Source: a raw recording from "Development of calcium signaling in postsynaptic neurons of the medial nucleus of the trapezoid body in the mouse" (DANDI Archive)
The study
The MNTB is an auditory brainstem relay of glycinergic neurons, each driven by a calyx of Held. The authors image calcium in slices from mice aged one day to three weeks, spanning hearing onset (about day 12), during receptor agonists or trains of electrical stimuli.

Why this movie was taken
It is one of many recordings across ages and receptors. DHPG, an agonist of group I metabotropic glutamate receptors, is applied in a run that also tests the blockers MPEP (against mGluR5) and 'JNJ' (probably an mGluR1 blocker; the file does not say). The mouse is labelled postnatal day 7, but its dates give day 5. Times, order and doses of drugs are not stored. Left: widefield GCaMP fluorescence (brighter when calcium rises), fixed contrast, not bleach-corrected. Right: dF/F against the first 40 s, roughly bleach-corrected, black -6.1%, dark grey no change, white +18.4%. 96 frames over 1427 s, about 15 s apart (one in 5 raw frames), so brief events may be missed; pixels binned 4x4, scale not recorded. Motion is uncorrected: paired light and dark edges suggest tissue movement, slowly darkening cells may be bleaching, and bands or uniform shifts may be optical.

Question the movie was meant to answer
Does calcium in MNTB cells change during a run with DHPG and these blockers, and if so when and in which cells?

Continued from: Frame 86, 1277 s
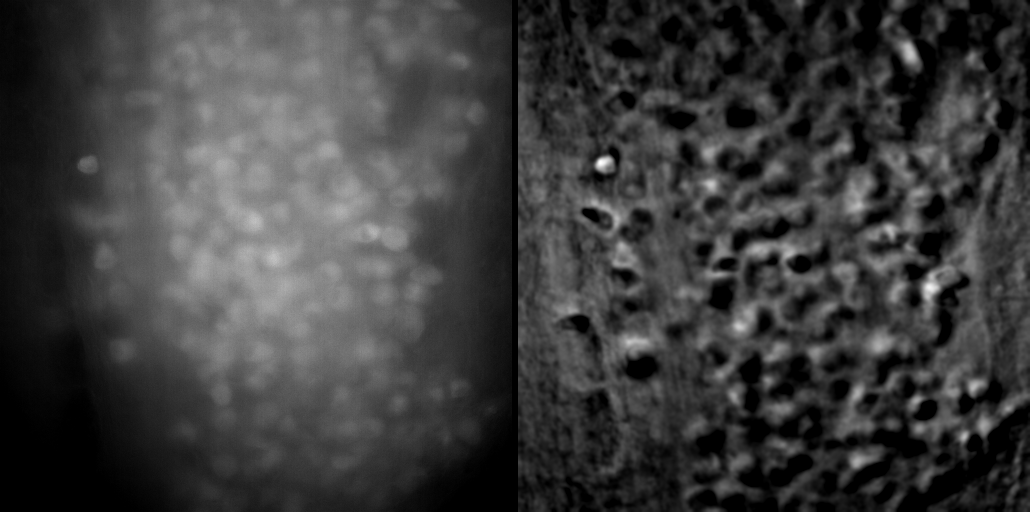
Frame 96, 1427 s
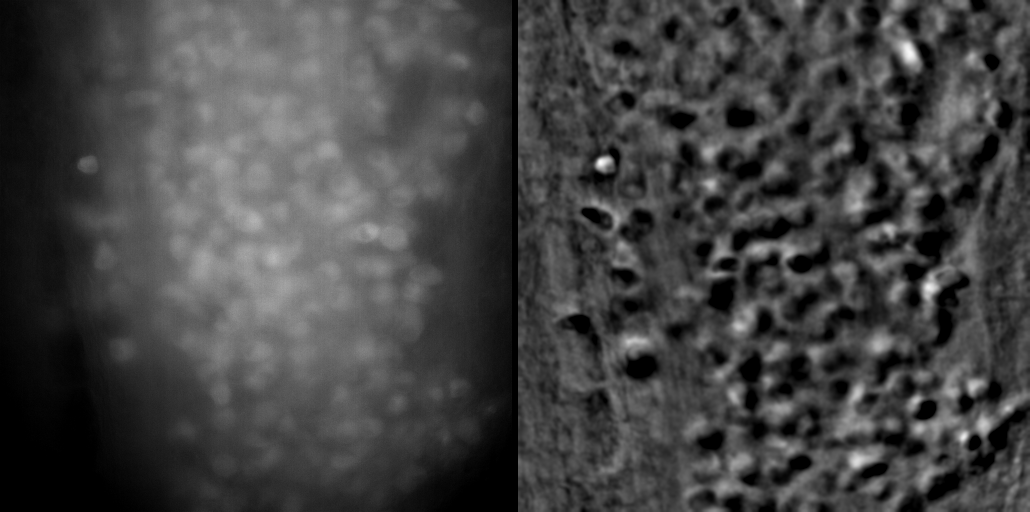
The MNTB neurons end the run without a visible calcium response of their own. By 1292 s, somata and cell-poor tissue toward both ends of the nucleus have recovered together from the optical dimming, which returns for single samples at 1367 and 1412 s. Through this stretch the same cells keep the same paired edges and none newly fills. The outlying neuron and its triangular neighbour stay bright; at least one bright margin cell fades slightly while widening, as expected of a cell leaving focus. The flank darkens slightly further, again without cell shapes, so its earlier lift is still fading rather than returning.

Over the whole run, then, no group of neurons shows the soma-filling rise expected from strong IP3-driven release or lasting calcium entry. The field did brighten twice, from about 150 to 345 s and from about 916 to 1172 s, but the packed neurons gained no clear excess light over cell-poor tissue either time. Effective block, weak receptor coupling at this age, depleted stores or poor drug delivery could each explain the silence, and the movie does not separate them. Rough bleach correction might absorb a slow, shared rise, and brief transients or small signals lost among the movement edges also remain possible.

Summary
MNTB principal neurons are glycinergic relay cells, each destined to be driven by one calyx of Held. DHPG should act on them through group I mGluRs, Gq and IP3, releasing calcium from stores and often recruiting calcium entry. At postnatal day 5 to 7, in a slice cut off from the cochlea, the neurons showed no visible calcium rise of their own during 1427 s. Their somata gained paired light and dark edges from about 60 s as the tissue drifted. The drift jolted at 300 s, slowed strongly by 541 to 586 s and crept on to the end. One outlying neuron brightened from about 90 s and stayed bright, but its soma sharpened from a blur to a compact outline, so focus is the main explanation. The whole field brightened twice, from about 150 to 345 s and from about 916 to 1172 s, peaking near 1036 s. In dF/F the cell-poor flank rose most (about 4 and 9%), but in the second episode dim and cell-packed tissue gained nearly the same absolute light, as added background would give. The ends of the nucleus, tissue included, also dimmed in brief optical shifts scattered through the run.

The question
The movie answers this only partly. It shows no large, sustained rise in the neurons: somata at 586, 931, 1112 and 1427 s keep largely the same paired edges, and no group fills. During the second brightening, somata changed by less than about 0.3% relative to their surroundings, and the packed nucleus gained no more light than the flank. By contrast, a DHPG-only recording from another day 7 mouse shows rises much larger in the GCaMP-rich nucleus than in dim tissue, so such responses can be seen in this kind of recording. Two other runs with the same three drugs show the same pair of field-wide brightenings, each lasting roughly 200 to 330 s. They may therefore mark solution changes, though no log confirms it. Brief transients between samples, small signals hidden by movement, and slow shared changes absorbed by bleach correction remain possible. The first episode is less clean, because early fading distorts the nuclear baseline. Without drug times, the movie cannot show when DHPG acted, whether it reached the cells, or whether MPEP and JNJ blocked it. It therefore cannot apportion a response between mGluR5 and mGluR1, or show that the receptors are silent at this age.

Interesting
1. The outlying neuron brightens as its apparent area shrinks by about 40%, while a bright cell on the opposite margin dims as it widens. The two margins probably moved oppositely through focus, as a tilting slice would. A calcium load in the outlying cell, or swelling of the other, is possible. Confidence in calcium is low. Repeated z-stacks with a calcium-insensitive red marker would test this.

2. The brightest, most filled somata at 0 s, including a conspicuous mid-nucleus pair, stand out much less from their neighbours by 1427 s, and they lose more contrast than the other cells. In acute neonatal cortical slices, GCaMP-filled neurons are calcium-overloaded, go with cell death and are commonest near the cut surface (PMC11232372). Such cells could here be recovering or leaking indicator, but bleaching and defocus could do the same. Confidence is low. Ratiometric imaging, a viability dye and a drug-free run would help.

3. The two field-wide brightenings lack visible glial shapes. Added background light, perhaps from a fluorescent solution, is likelier than glial or neuropil calcium; confidence is fairly high for the second episode and moderate for the first, while the source is a guess. Imaging each drug over GCaMP-free tissue, with logged perfusion times, would test the first; GCaMP restricted to astrocytes would test glia, and axon- or dendrite-targeted GCaMP would test neuropil.

